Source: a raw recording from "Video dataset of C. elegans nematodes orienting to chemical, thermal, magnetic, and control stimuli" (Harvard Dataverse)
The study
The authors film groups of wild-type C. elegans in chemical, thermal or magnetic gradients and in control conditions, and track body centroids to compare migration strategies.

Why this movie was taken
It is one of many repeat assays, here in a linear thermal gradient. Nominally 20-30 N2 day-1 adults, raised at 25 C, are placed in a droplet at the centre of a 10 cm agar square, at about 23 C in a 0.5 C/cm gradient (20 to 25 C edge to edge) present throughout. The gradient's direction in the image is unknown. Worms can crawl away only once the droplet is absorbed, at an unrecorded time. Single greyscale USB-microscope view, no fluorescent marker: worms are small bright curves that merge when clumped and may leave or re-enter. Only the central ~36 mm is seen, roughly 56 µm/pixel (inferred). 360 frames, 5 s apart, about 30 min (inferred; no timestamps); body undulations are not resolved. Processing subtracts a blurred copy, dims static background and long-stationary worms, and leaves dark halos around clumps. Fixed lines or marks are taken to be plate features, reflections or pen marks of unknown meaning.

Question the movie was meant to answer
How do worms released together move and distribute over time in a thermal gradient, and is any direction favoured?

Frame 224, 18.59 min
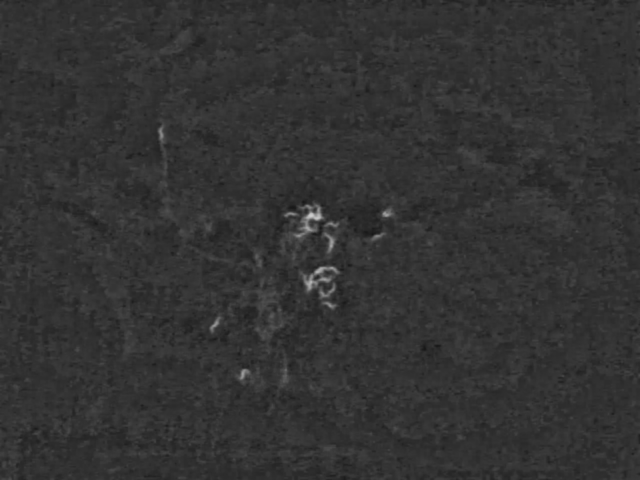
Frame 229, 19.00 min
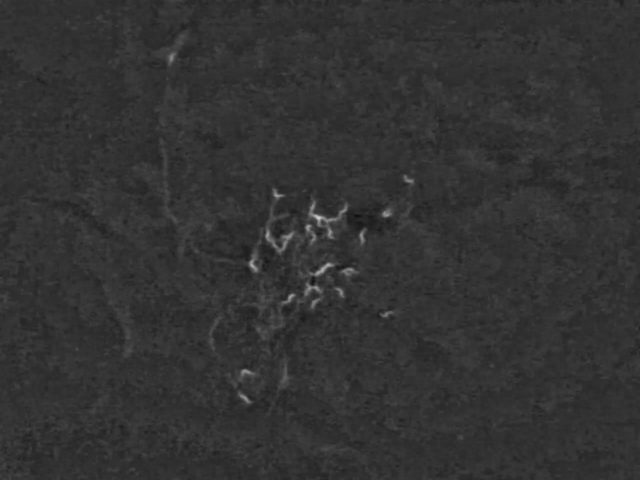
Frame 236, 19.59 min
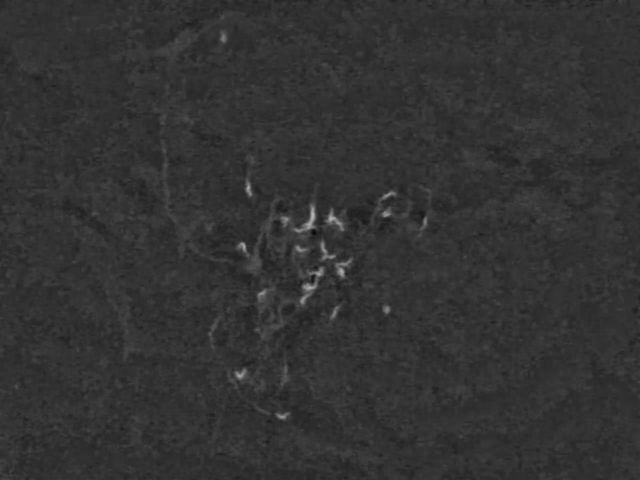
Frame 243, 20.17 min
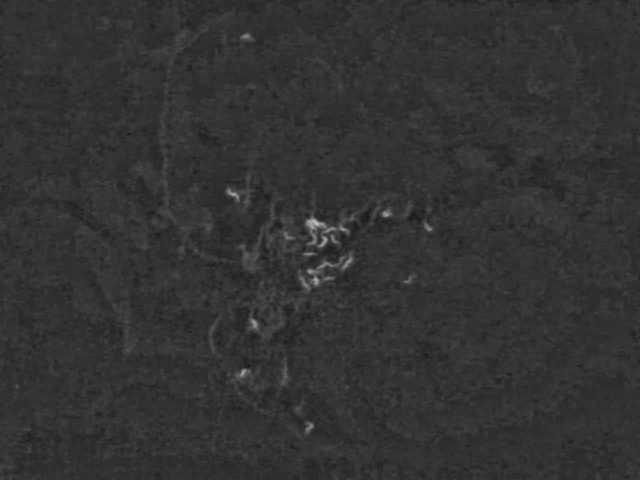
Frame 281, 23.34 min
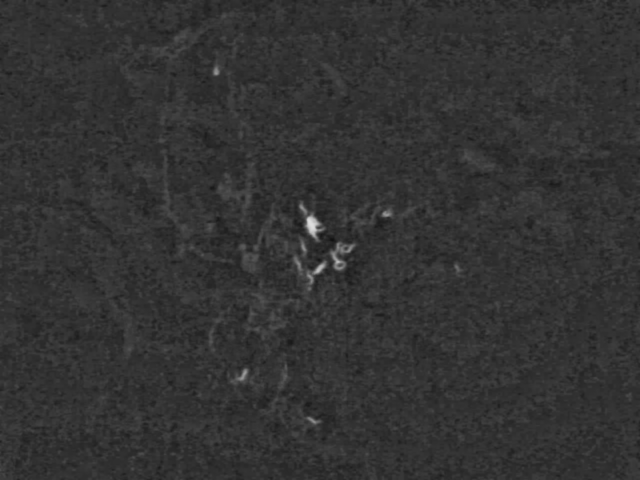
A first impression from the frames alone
The upper mass re-forms on its own former spot after a full unravelling; the lower one re-forms elsewhere. Seen: the packed upper cluster at 17.09 min and the one at 22.17 min lie within a few tenths of a millimetre of each other relative to the fixed spot, although the group had opened into mostly separate worms at 19.0 min. The lower group repacks by 24.67 min about 1.5 mm or more from its 17.09 min position, toward the upper group's far flank. Inference: a local property of the agar (moisture pit, secreted or carried-over chemical, bacterial residue) may mark the upper site, while the lower aggregate is positioned by contact alone. Alternatively, a few worms never left the upper spot and seeded regrowth. The notes report regathering but not this difference in site fidelity.

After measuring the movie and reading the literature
Both worm clumps re-formed on their old spots
After two clumps of worms loosened, both (2 of 2) packed together again close to where they had been, with worms still present at each spot throughout, and the lower clump later gave way to a neighbouring knot, so the upper spot does not look special.

The test that would decide between a marked site and resident worms, removing the worms and adding naive ones, cannot be run on these films, and a comparison I could run did not separate them.

Two clumps of adult worms sit about 3 mm apart near the release point. At about 18.6 min both open, and within minutes worms pack together again. The first reader proposed that the upper clump returned to its spot while the lower rebuilt elsewhere, so something in the agar might mark the upper site.

The first half holds. Against a reference stable to half a pixel, the upper clump is back within 5 px, then 2-3 px (0.15-0.3 mm). The second half does not: 2 of 2 clumps returned. Between frames 244 and 275 the lower also re-formed, smaller, 4-7.5 px (0.24-0.42 mm) from its old centre. From about frame 274 its worms pass to a neighbouring knot 1.8 mm away, in a place occupied since frame 227. Sparse still frames hid this step. A milder difference survives: the upper returned closer, larger and for longer. But it is not anchored, having wandered about 1.1 mm before the burst and about 1 mm by the end.

Nor was the unravelling complete. Worm signal near each site never fell to its late floor: 124 px against 7 at the lower site with a strict threshold, with at least 72% and 87% successive-frame overlap. The likeliest account, inferred at about 60%, is that worms which stayed near each core were where neighbours regathered. Water-film adhesion, shown in far denser cultures (PMC6379388), and neighbour-dependent slowing and reversal (PMC6522220) could hold such knots; neither was tested here.

Of five other movies, one (LINTTX_2) repeats the return, mostly within 1-4.5 px, also with worms present throughout (3 of 3 re-formed clumps). Its second early site, once vacated, was crossed but not rebuilt. Against the account, three movies (LINTTX_13, LINTTX_6, LINCTRL_8) loosened, kept worms at the site and did not repack, so residents are not enough; what else is needed is unknown. The resident centroid and the old centre predict the re-formed position about equally. The fifth movie stayed packed.

Dark dots at the old centres lie where clumps had long sat and are expected from background subtraction. A chemical or moisture mark remains possible, but the upper/lower contrast offered for it does not stand. The dataset record is silent in the part read and the preprint could not be found. This is ordinary aggregation of low interest.

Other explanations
1. Local agar mark (moisture, secretion, bacterial residue), at one or both sites: about 15% as main cause; under 5% for a mark at the upper site only. For: return within 0.15-0.4 mm in 3 of 3 re-formed clumps; old centre predicts as well as residents. Against: both sites refilled; the upper mass wandered about 1 mm before and after; LINTTX_2's vacated site was crossed and not reclaimed. The decisive test, removing worms and adding naive ones, cannot be run on these films. Dark dots at former centres are not evidence of a pit: they lie on pixels occupied 77-93% of pre-burst frames, as background subtraction would give (LINTTX_2 0.87).

2. Remnant droplet or water film holding worms: about 20% as main cause, and compatible with the above. For: worms line a hollow arc in frames 246-262. Against: no liquid edge resolved; some worms already free at frame 1.

3. Drift or clip splicing: under 2%, excluded for the burst interval.

4. Thermal pull: under 5% (inference): sites about 3 mm apart differ by 0.15 C at most in the nominal gradient, whose direction is unknown.

5. Chance within a small cloud: not excluded. No formal null was run on re-formation position; the percentile ranks describe only two sites.

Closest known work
Nearest: PMC6379388 (passages read). C. elegans form dynamic networks of bundle aggregates; colliding worms are held by surface tension of the water around them; aggregates fluctuate and split. Same: clumps that loosen and rejoin. Differs: very high density (over 200,000 worms), dog-food agar, no test of return to a former spot.

PMC6522220 (passages read): npr-1 aggregation through cluster-edge reversals, density-dependent speed and taxis to neighbours; N2 aggregate only transiently and disperse. Same: rules by which a knot can recruit. Differs: on food, N2 not persistent.

PMC3254649 (passages read): indole ascarosides attract and aggregate N2 hermaphrodites. Supports a possible chemical mark; former clump sites not tested.

PMC12757804 (not opened, abstract only): starved worms gather on a putative chemoattractive extracellular material over seven days. Different timescale.

Left as new: only the description that small N2 groups in these assays can reopen and re-form within 0.15-0.4 mm of the same spot, in 2 of 6 movies.

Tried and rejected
Drift or wrong reference: rejected for the burst interval. Dark dots as pits: rejected. A dark-pixel correlation in the main movie picked up other dark areas and was uninformative; replaced by occupancy at the dots. Resident centroid or density peaks against old centre as predictor: did not discriminate. 'Residents are enough to regrow a clump': rejected by three movies. Clump detection check: at smoothed threshold 60 both clumps are found before the burst and none at frame 229. Individuals were not tracked because worms merge. LINCTRL_7 clump areas were unusable because grid lines join the mask.

Processing: background dimming can make the dark dots and weaken long-stationary worms, and blur subtraction makes halos; neither would move clump centroids by the 1.8 mm reported. The still-frame excerpt did produce the contrast: no enlarged intermediate frames showed the lower clump's return.

